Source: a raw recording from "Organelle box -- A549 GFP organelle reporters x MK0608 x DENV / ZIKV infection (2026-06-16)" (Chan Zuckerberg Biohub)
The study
Live human A549 lung adenocarcinoma cells carrying a GFP organelle marker and an mCherry virus reporter are filmed with or without dengue or Zika virus, and with MK-0608 (an inhibitor of viral genome replication) or DMSO vehicle.

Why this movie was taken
It is one of 8 fields of the uninfected, 30 µM MK-0608 condition, a control for the drug without virus; related wells are uninfected with DMSO and dengue-infected with either treatment. Top left: GFP-SEC61B (endoplasmic reticulum). Top right: label-free phase, one plane. Bottom left: mCherry pAL40, a dengue infection sensor; from general knowledge, not the record, such sensors are anchored in the endoplasmic reticulum and move into the nucleus when cut by viral protease. Bottom right: merge, GFP green, mCherry magenta. Spinning-disk confocal, 0.353 µm per pixel; 4 frames at 0, 6, 12 and 18 h after the first frame. GFP is a maximum projection that may not span the whole cell depth. Display gamma 0.7, fixed contrast, brightest parts can saturate; bleaching, drift and focus are uncorrected. Cells can move, divide or detach unseen between frames, and fields of one well may overlap.

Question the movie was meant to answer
Without virus but with the drug, do the endoplasmic reticulum marker, the sensor's distribution and the cells change over 18 h, and if so how?

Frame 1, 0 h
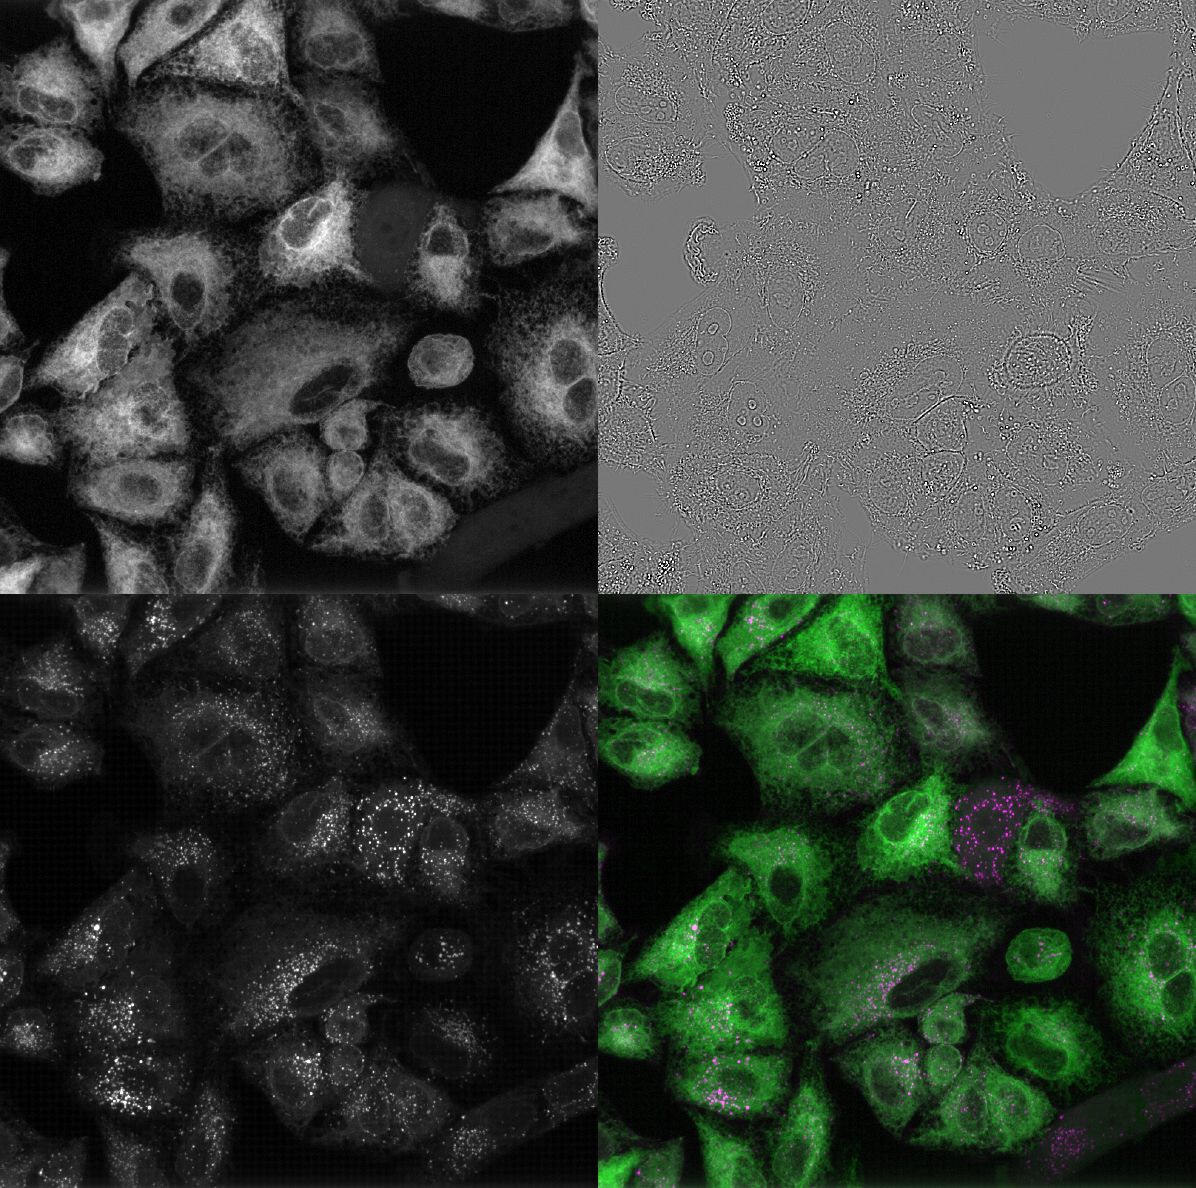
These A549 lung carcinoma cells carry two reporters of one membrane system. SEC61B belongs to the translocon, the channel that passes new proteins into the endoplasmic reticulum (ER), so GFP-SEC61B marks the ER and the nuclear envelope continuous with it. Dengue remodels this membrane for replication, and its protease should release the sensor's mCherry into the nucleus. MK-0608, a nucleoside analogue, blocks viral RNA synthesis; with no virus here, any change would reflect the drug, imaging or ordinary culture life.

At the start, most cells look adherent and healthy, with ER dense around the nucleus, thinning to a lacy network at the spread edges, and a continuous nuclear rim. The large cell with a bright seam between nuclear profiles is probably binucleate or has a deeply folded envelope, and another large cell at the field's edge has two touching nuclei, so unusual nuclei are part of the baseline. A few compact, rounded cells could be dividing, newly divided or poorly attached; one frame cannot tell.

The sensor shows faint ER and nuclear-rim signal, with nuclei darker than the ER around them, as expected if uncleaved. Its bright perinuclear puncta are probably lysosomes, where mCherry stays fluorescent (known from autophagy work, PMC3931630), though autofluorescence could contribute. Three cells nearly lacking GFP, one between neighbours by the open gap and two lying end to end in a band at the lower right edge, still have puncta, so these are not GFP bleed-through. Expression clearly varies between cells before any time has passed.

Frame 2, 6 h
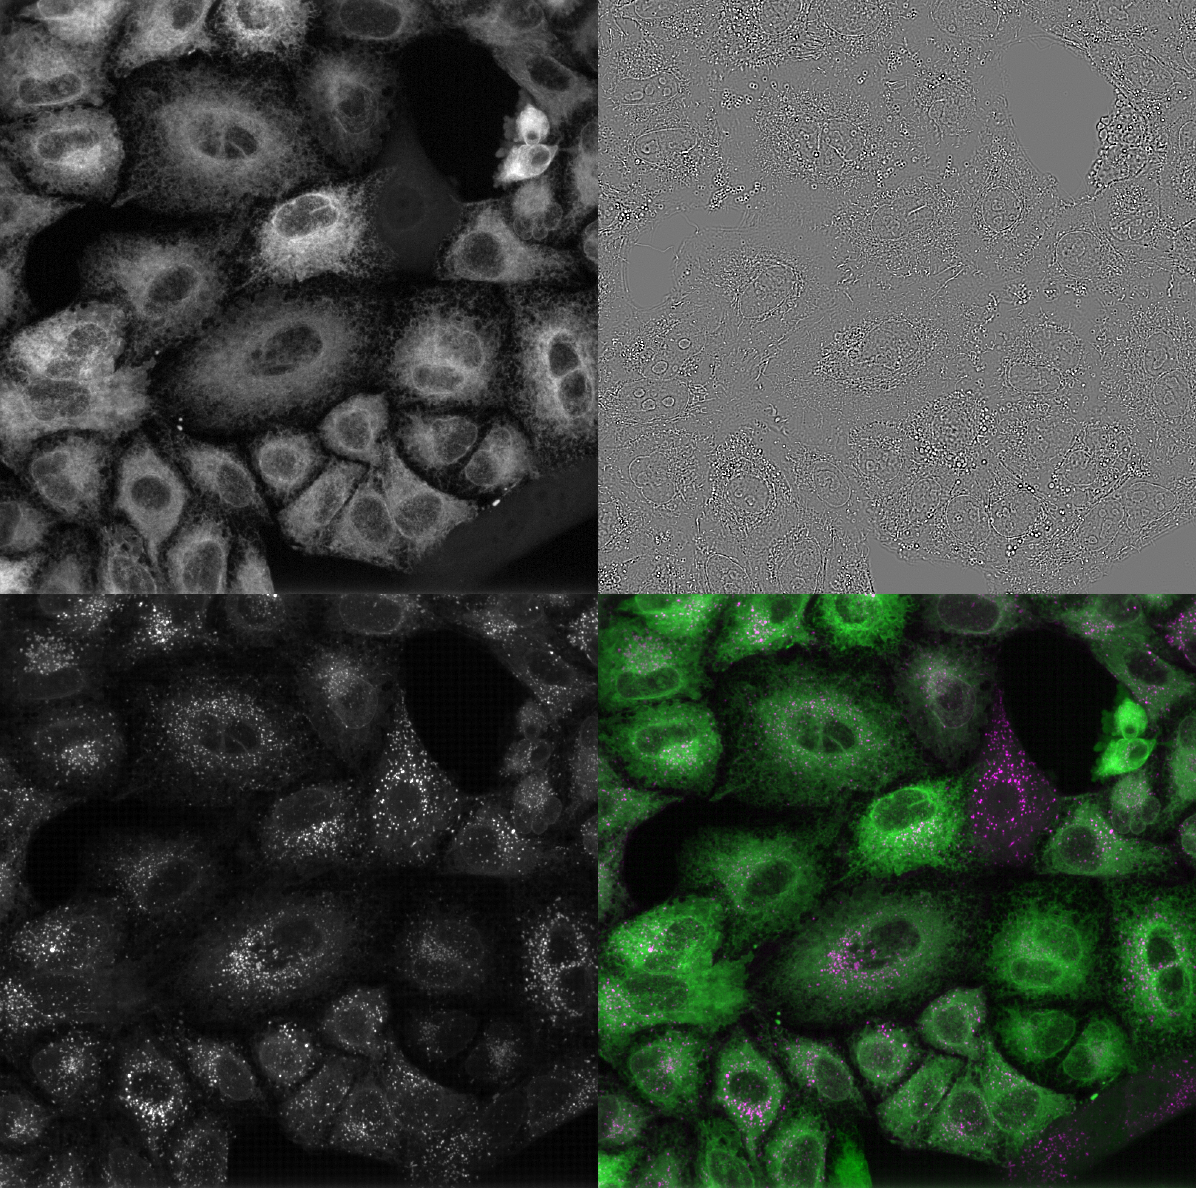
With drug but no virus, the cells keep crawling, spreading and probably dividing, while the ER stays intact. Both open gaps shrink as neighbours move in, bare ground falling from about 10% to 4% of the field, and the GFP-poor cell stretches a tapered process along one gap's edge. The compact, rounded cells have given way to flatter cells with lacy ER, which favours division over poor attachment, though six hours unseen makes lineages uncertain. The roundest of them, right of centre, is replaced by one flat cell with two nuclei and puncta gathered between them, so it probably left mitosis without finishing cytokinesis. Just below, two small cells now share the space of one, a probable division; one of them shows two nuclear profiles. A compact, GFP-bright pair borders the gap where one bright triangular cell stood, and may be its daughters, although its blebbed outline could also mean stress.

The large multilobed cell keeps its nuclear seams, so it was not simply caught finishing division. In the big elongated cell, puncta gather beside the nucleus around dark, ER-free pockets, possibly vacuoles or indentations.

Elsewhere the sensor remains in perinuclear puncta and faint ER, and nuclei stay dim, giving no sign of cleavage. The drug causes no obvious early ER collapse or widespread death, but its effect on growth needs the DMSO comparison.

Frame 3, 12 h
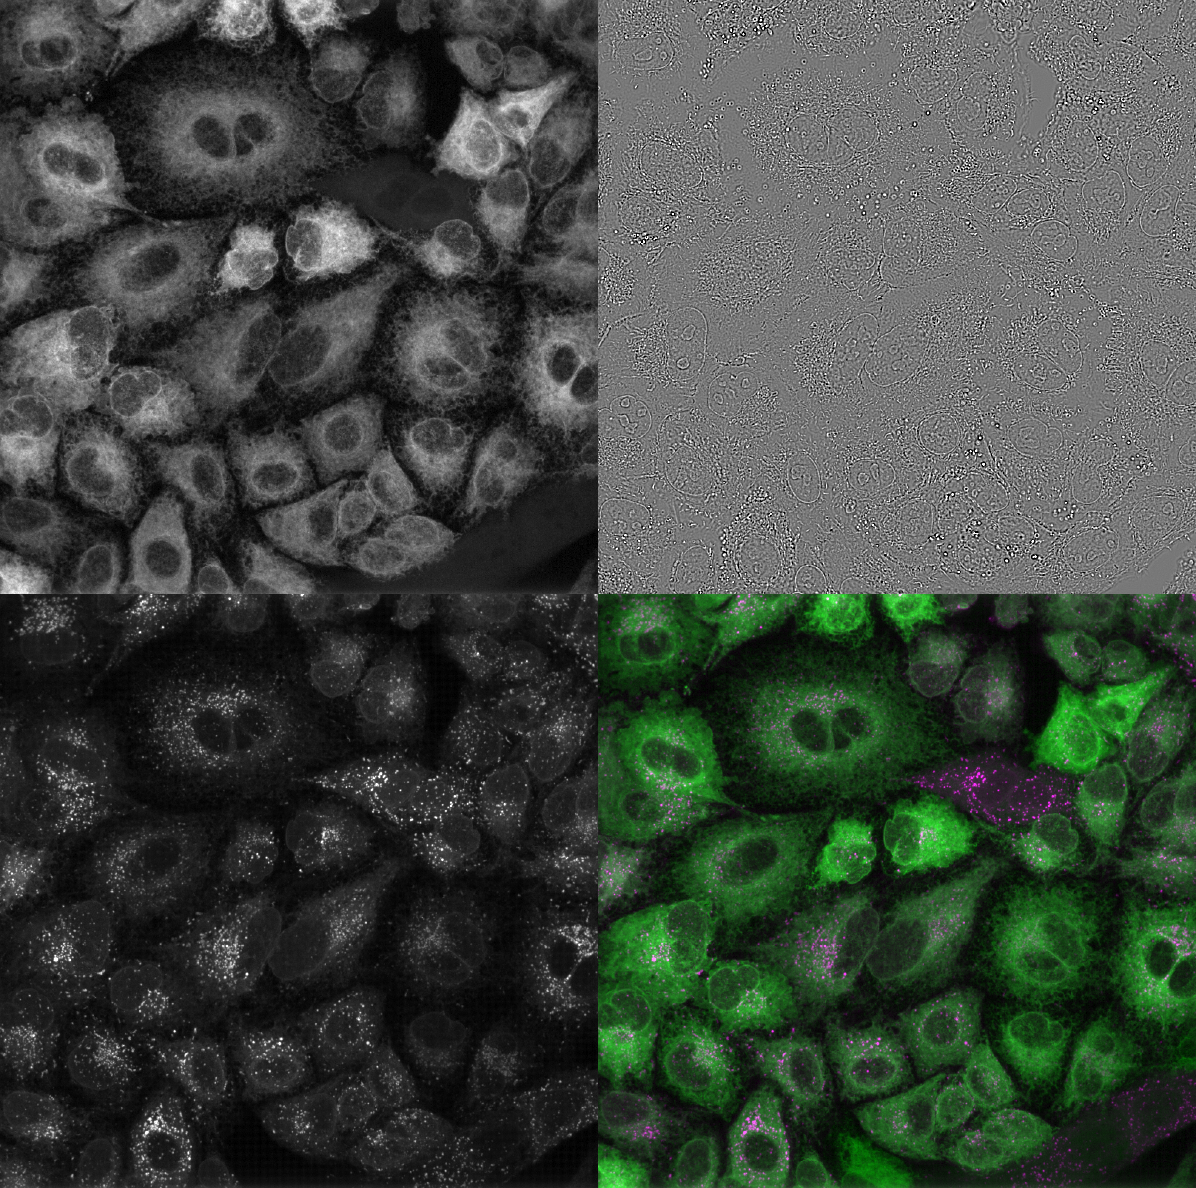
The uninfected cells apparently keep dividing under MK-0608, and their daughters spread until almost no bare ground is left. Where the big elongated cell lay, two cells now sit with their nuclei almost touching, each with a continuous ER-marked rim, so it probably divided. The one nearer the old puncta cluster carries roughly twice as many, as unequal sharing of lysosomes would give. The GFP-poor cell by the gap, which had one nucleus six hours ago, now has two nuclei side by side, each with puncta around it, while a tapered process points away from the shrinking gap. Its nucleus has probably divided; no boundary shows whether the cytoplasm did. The GFP-bright central cell probably divided too, although its smaller neighbour's lobed nucleus could also reflect stress.

The two pale cells with strong ER sensor relative to GFP need no division to explain them, because two neighbours with this balance already stood there at the start.

The compact bright pair by the gap has flattened and spread, favouring recovery after division over stress. The cell right of centre keeps two nuclei, now pressed together along a bright ER-marked seam, and the large multilobed cell still has not split. The ER remains lacy and no nucleus clearly fills with mCherry, so there is still no sign of sensor cleavage.

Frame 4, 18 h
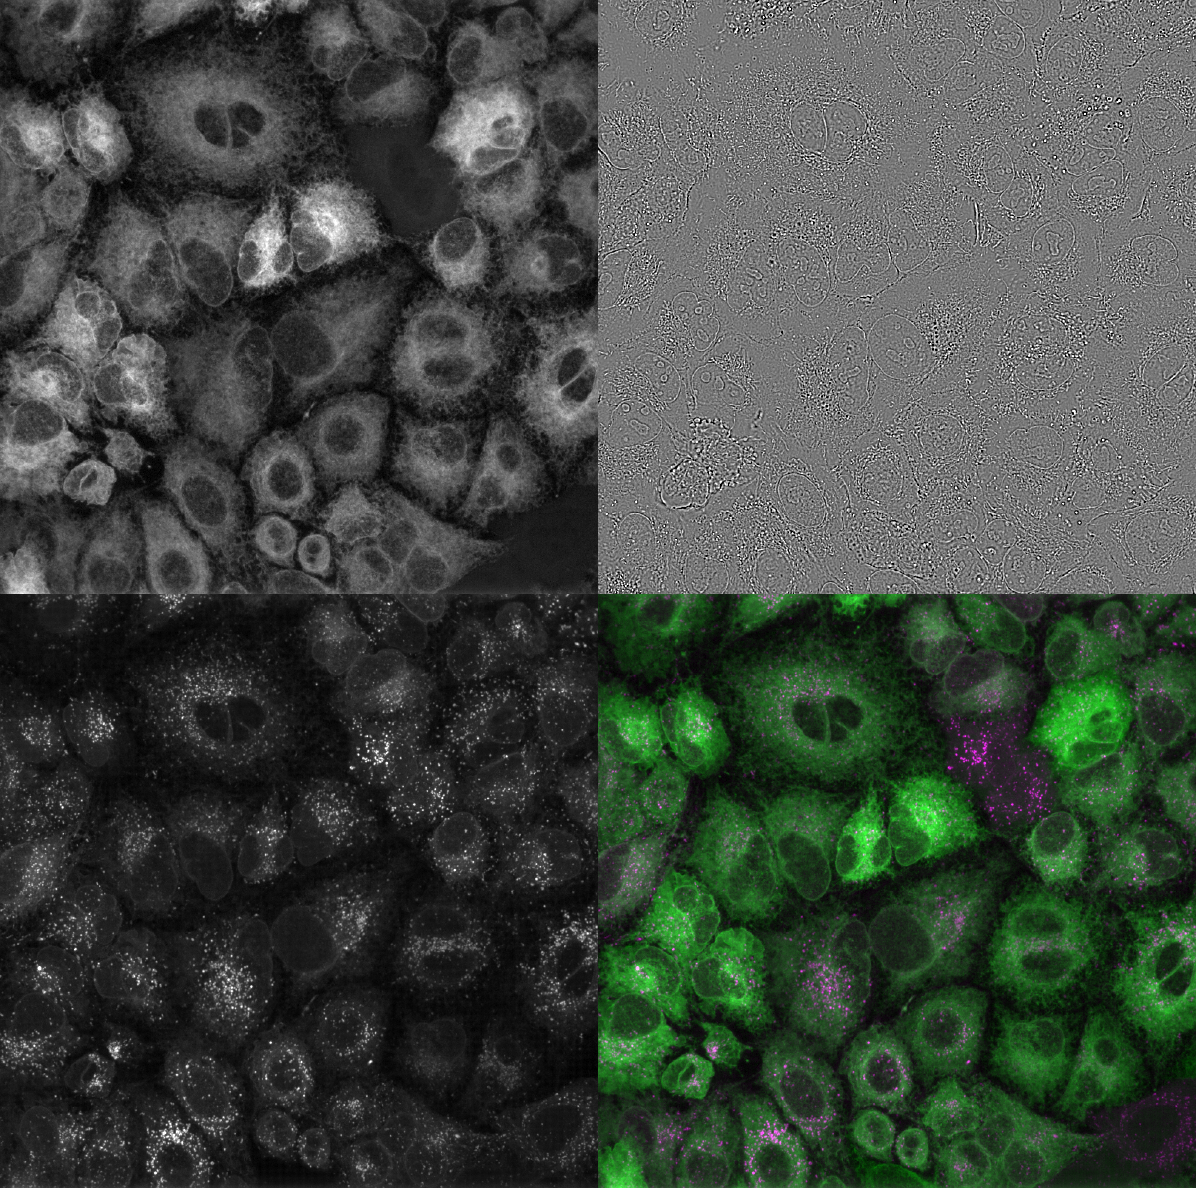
Without virus, the culture now fills the field under MK-0608, and one cell is either dying or dividing badly. Near the lower left, a flat cell's place is taken by two shrunken, ragged bodies, blebbed in phase; one holds a dense sensor clump and no clear nucleus, the other a folded but ER-rimmed nucleus. The unequal bodies suggest death, but the blebbed pair seen by the gap at 6 h looked almost as ragged and later spread, so this frame cannot decide. Two small, round cells with smooth nuclei of unequal size, at the bottom of the field, may be new daughters, though small cells were already packed there. Two flat cells with adjacent nuclei where one lay left of centre suggest another division.

In the binucleate-looking cell right of centre, the nuclei have moved apart, with ER and puncta between them but no visible boundary, so they still seem to share a cytoplasm. The GFP-bright pair is now one continuous mass with several nuclear profiles, so overlap or incomplete separation weakens my reading of a clean division. The GFP-poor cell or pair has lost its tapered process and filled the former gap, with two dim nuclei and two puncta clusters but still no visible boundary.

The ER stays lacy and nuclei show no clear sensor accumulation. DMSO fields also hold multilobed nuclei and shrunken bodies at this stage, so neither points specifically to the drug.

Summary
GFP-SEC61B marks ER continuous with the nuclear envelope. The sensor should stay on ER until viral protease cuts it, and no virus is present. Its bright puncta are probably lysosomes holding persistent mCherry, perhaps with autofluorescence. At 0 h the cells have dense perinuclear ER, lacy edges and dim nuclei, with open gaps between groups. By 6 h they have spread, bare ground has fallen from about 10% to 4%, a rounded cell right of centre has become one flat binucleate-looking cell, and the cell below it has probably divided. By 12 h two cells replace the big elongated cell, and the GFP-poor cell by the gap has two nuclei where it had one. By 18 h the field is full, and two shrunken, blebbed bodies at lower left are either dying or the products of a troubled division. The GFP-bright pair seen at 6 h has become one mass with several nuclear profiles, so its division remains doubtful. The large multilobed cell never splits. ER stays continuous and lacy in nearly all cells throughout.

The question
The cells change mainly by dividing, moving and crowding; the ER marker and sensor keep their basic distribution. No nucleus fills with sensor in any frame. In a dengue-infected DMSO field, by contrast, mCherry fills most nuclei by 12 to 18 h and ER condenses beside the nucleus by 18 h, so the reporters would have shown infection. Puncta number per field rises by roughly 40%, but it also rises in DMSO fields, so it probably follows crowding or continued accumulation rather than the drug. GFP signal within cells falls about 15%, which bleaching or crowding could explain. Gaps close in the DMSO fields too, and they contain multilobed nuclei and shrunken bodies, so nothing seen here is clearly drug-specific. The movie argues against gross ER collapse or spontaneous sensor cleavage, but few fields, one well per condition and four time points cannot exclude slower growth, subtle ER stress or a small rise in death or multinucleation.

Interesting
First, cytokinesis may have failed. The rounded cell's two nuclei at 6 h press together along an ER-marked seam at 12 h, then separate by 18 h with ER and puncta between them and no visible boundary. Confidence is moderate, as the key hours are unseen. Filming every five minutes with DNA and membrane markers, with and without drug, would test it.

Second, puncta may be shared unequally at division. One apparent daughter of the elongated cell holds about twice as many as the other at both 12 and 18 h. Human neural stem cells inherit lysosomes asymmetrically (PMC8836802), but whether A549 cells do is unknown. Confidence is moderate for the difference, low for its cause. LysoTracker or LAMP1 labelling with faster tracking would follow their inheritance.

Third, reporter balance may be stable and heritable. Two neighbouring sensor-rich, GFP-low cells are there from 0 h and a pair like them persists to 18 h, and the GFP-poor cell stays GFP-poor after its nucleus doubles. This suggests clonal copy number or silencing. Confidence is low to moderate, as few lineages can be followed. Lineage tracking, sorting and regrowth would test it, with unlabelled cells controlling for autofluorescence.

